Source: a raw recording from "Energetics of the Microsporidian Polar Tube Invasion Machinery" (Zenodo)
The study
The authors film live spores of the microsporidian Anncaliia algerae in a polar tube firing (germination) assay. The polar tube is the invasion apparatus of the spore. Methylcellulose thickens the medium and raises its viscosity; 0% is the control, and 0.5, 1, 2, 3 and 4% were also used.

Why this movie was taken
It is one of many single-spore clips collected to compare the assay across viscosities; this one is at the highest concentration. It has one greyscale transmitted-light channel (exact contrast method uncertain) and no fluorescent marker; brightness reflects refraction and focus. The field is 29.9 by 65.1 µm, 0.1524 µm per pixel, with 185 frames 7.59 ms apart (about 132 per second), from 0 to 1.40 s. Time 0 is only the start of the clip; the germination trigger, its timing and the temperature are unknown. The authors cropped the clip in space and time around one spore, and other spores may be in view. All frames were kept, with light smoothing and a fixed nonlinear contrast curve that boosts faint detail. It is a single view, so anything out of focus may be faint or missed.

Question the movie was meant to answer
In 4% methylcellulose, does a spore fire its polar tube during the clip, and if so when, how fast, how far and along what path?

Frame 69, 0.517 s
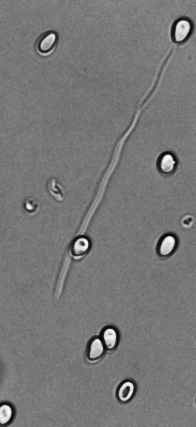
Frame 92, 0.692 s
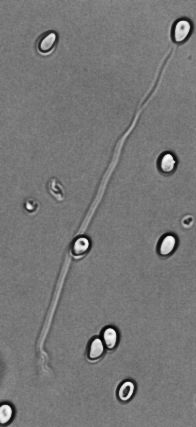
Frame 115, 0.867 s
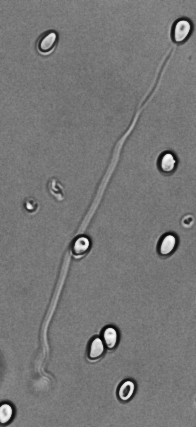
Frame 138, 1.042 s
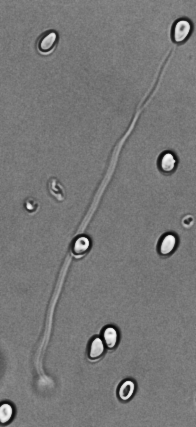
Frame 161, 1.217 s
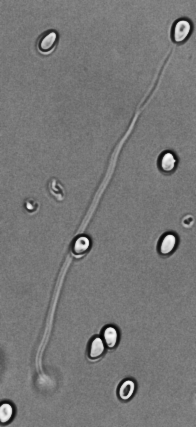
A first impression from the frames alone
Dark internal spot appears near peak tip speed and keeps enlarging after extension ends. Frames show: the interior is uniformly bright early. A spot is faint from about 0.5 s, clear by 0.593 s and still growing to about 1.2 s. A comparable spot in an unfired neighbour stays constant until the focus shift near 1.27 s. Established knowledge: the posterior vacuole is thought to expand to expel the sporoplasm. Inference: the spot may be that vacuole, or the space left by the departing tube. Its onset near the switch from acceleration to deceleration would make it an internal clock for the firing stage. Growth after the tip stops argues that it does more than fill the volume of the exiting tube. The organelle is not identified.

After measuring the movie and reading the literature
Dark patch grows inside a firing spore
In one well-focused spore a faint inner dark spot fades as the tube starts to fire, then returns and darkens for about 0.8 s, probably because the spore is emptying, though what the spot is was not tested and focus change is not fully excluded.

First, what could not be tested. The claim that the spot is an expanding vacuole needs a focal series, a label and linear intensities; this movie is one focal plane with a nonlinear display curve. The claim of an internal clock needs the same timing in many spores, and came out against.

When an Anncaliia algerae spore fires, the tube turns inside out through one end and the infectious contents follow. In this spore a dark spot does grow. Its contrast rises from about zero to 0.40 between 0.40 and 1.2 s, while an unfired neighbour's spot stays nearly constant until the final focus shift. About half of the rise comes after the tip has run its straight 50 um at 0.58 s, though the tip goes on writhing beyond my tracked path.

The rest of the description needs narrowing. A faint spot is already there in frame 1 and fades as firing begins. It returns while the tip is still accelerating, about 18 um out, and not at the turn to slowing. It sits only about 0.3 um behind the spore centre.

The interior also widens and dims while the outline, after an early 6% increase, stays or shrinks slightly; unfired neighbours scarcely change. I infer that contents are leaving and that a low-index compartment becomes visible. The early fading during dimming does not fit simple emptying and remains unexplained.

Of six firing spores identified in five movies, three show emergence and growth; only this one has steady focus, and one of the others is a second late. In two more, dark bodies exist before or early in firing, and in the sixth a focus jump intervenes. A seventh movie-level candidate, 4% Spore 5, gave no secure source spore.

Could imaging have made it? A spore that does not fire in another clip loses and regains a spot by focus alone, and tube beside our spore also loses contrast, so local focus or tilt stays a serious rival. The global shift at the end has a different signature, with brighter, larger spores, but the opposite direction is untested. The nonlinear curve can compress contrast in a bright interior, so some apparent growth may be display; it cannot alone explain the fade while the surroundings dimmed. All frames were kept, so selection of frames or averaging is not the cause.

The source paper measures tube motion in these films and reports vacuole expansion from fixed spores, citing live expansion in another species. What remains new is one unlabelled time course, of modest interest.

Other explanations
1. Focus or tilt of the firing spore itself, about 20%. For: a non-firing spore loses and regains a spot by focus alone; the early fade coincides with outline growth 463 to 492 px; tube contrast beside the spore falls 15 to 9 over 0.36-0.97 s while tube further along holds, and the later global focus shift lowers it again (8.9 to 3.8), so the tube may have left focus locally. Against: neighbours are steady; in the final global shift outlines and brightness rise and the spot weakens, unlike the firing phase. The opposite focal direction is untested.
2. Real posterior vacuole swelling as the main cause, about 12%. For: published in fixed spores of this species; dark area grows. Against: transmitted-light area is not volume, and dimming alone could reveal it.
3. Wall buckling, or gas/cavitation bubble, about 8%. For: the paper proposes both, with Model 5 mean times 0.36-0.71 s, and onset is ~0.33 s after the tip is first detected. Against: slow rise over 0.8 s, outline loss only ~3%, spot predates firing.
4. Void left by the tube coils, or another cause, about 2%.

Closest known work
Nearest opened: PMC10942582. Same species and films; vacuole larger after germination, spores emptied. Left as new: only an unlabelled live time course of a dark spot in one well-focused spore, whose identity is unknown. The cited Troemel and Becnel 2015 live vacuole expansion in Edhazardia aedis is nearer in kind; not opened, known only from the citation.
PMC7526891 (opened, passages): same species, live nuclei rearrange and leave ~500 ms after firing, past ~50% extension; differs in following nuclei.
PMC10381864 (opened, passages): review; vacuole swelling accompanies germination.
PMC2742732 (opened, passage on the word vacuole): micrograph of germinated spores, nothing on a dark spot.
PMC10931468 (opened; no match to 'vacuole', 'bright', 'phase contrast', 'spore coat').
PMC10865828 (search abstract only): polaroplast forms the sporoplasm membrane.

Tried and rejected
Envelope tip tracking jumped where the path crosses a neighbour; replaced by arrival times. Spot masks in checks failed and were discarded. Fixed-box threshold areas fall first (e.g. 39 to 18 px at the 15% threshold) then rise to 51; the box may include rim pixels, so the late rise agrees but absolute areas are not used. The neighbour's dark area is not perfectly flat (29, up to 31-32, down to 25 px). Interior segmentation failed on many frames for 1% Spore 9 and 4% Spore 7, leaving those by eye. The -0.82 correlation of spot and tube contrast joins two trends and is not evidence of cause. Focal series, refocusing and labelling could not be done.

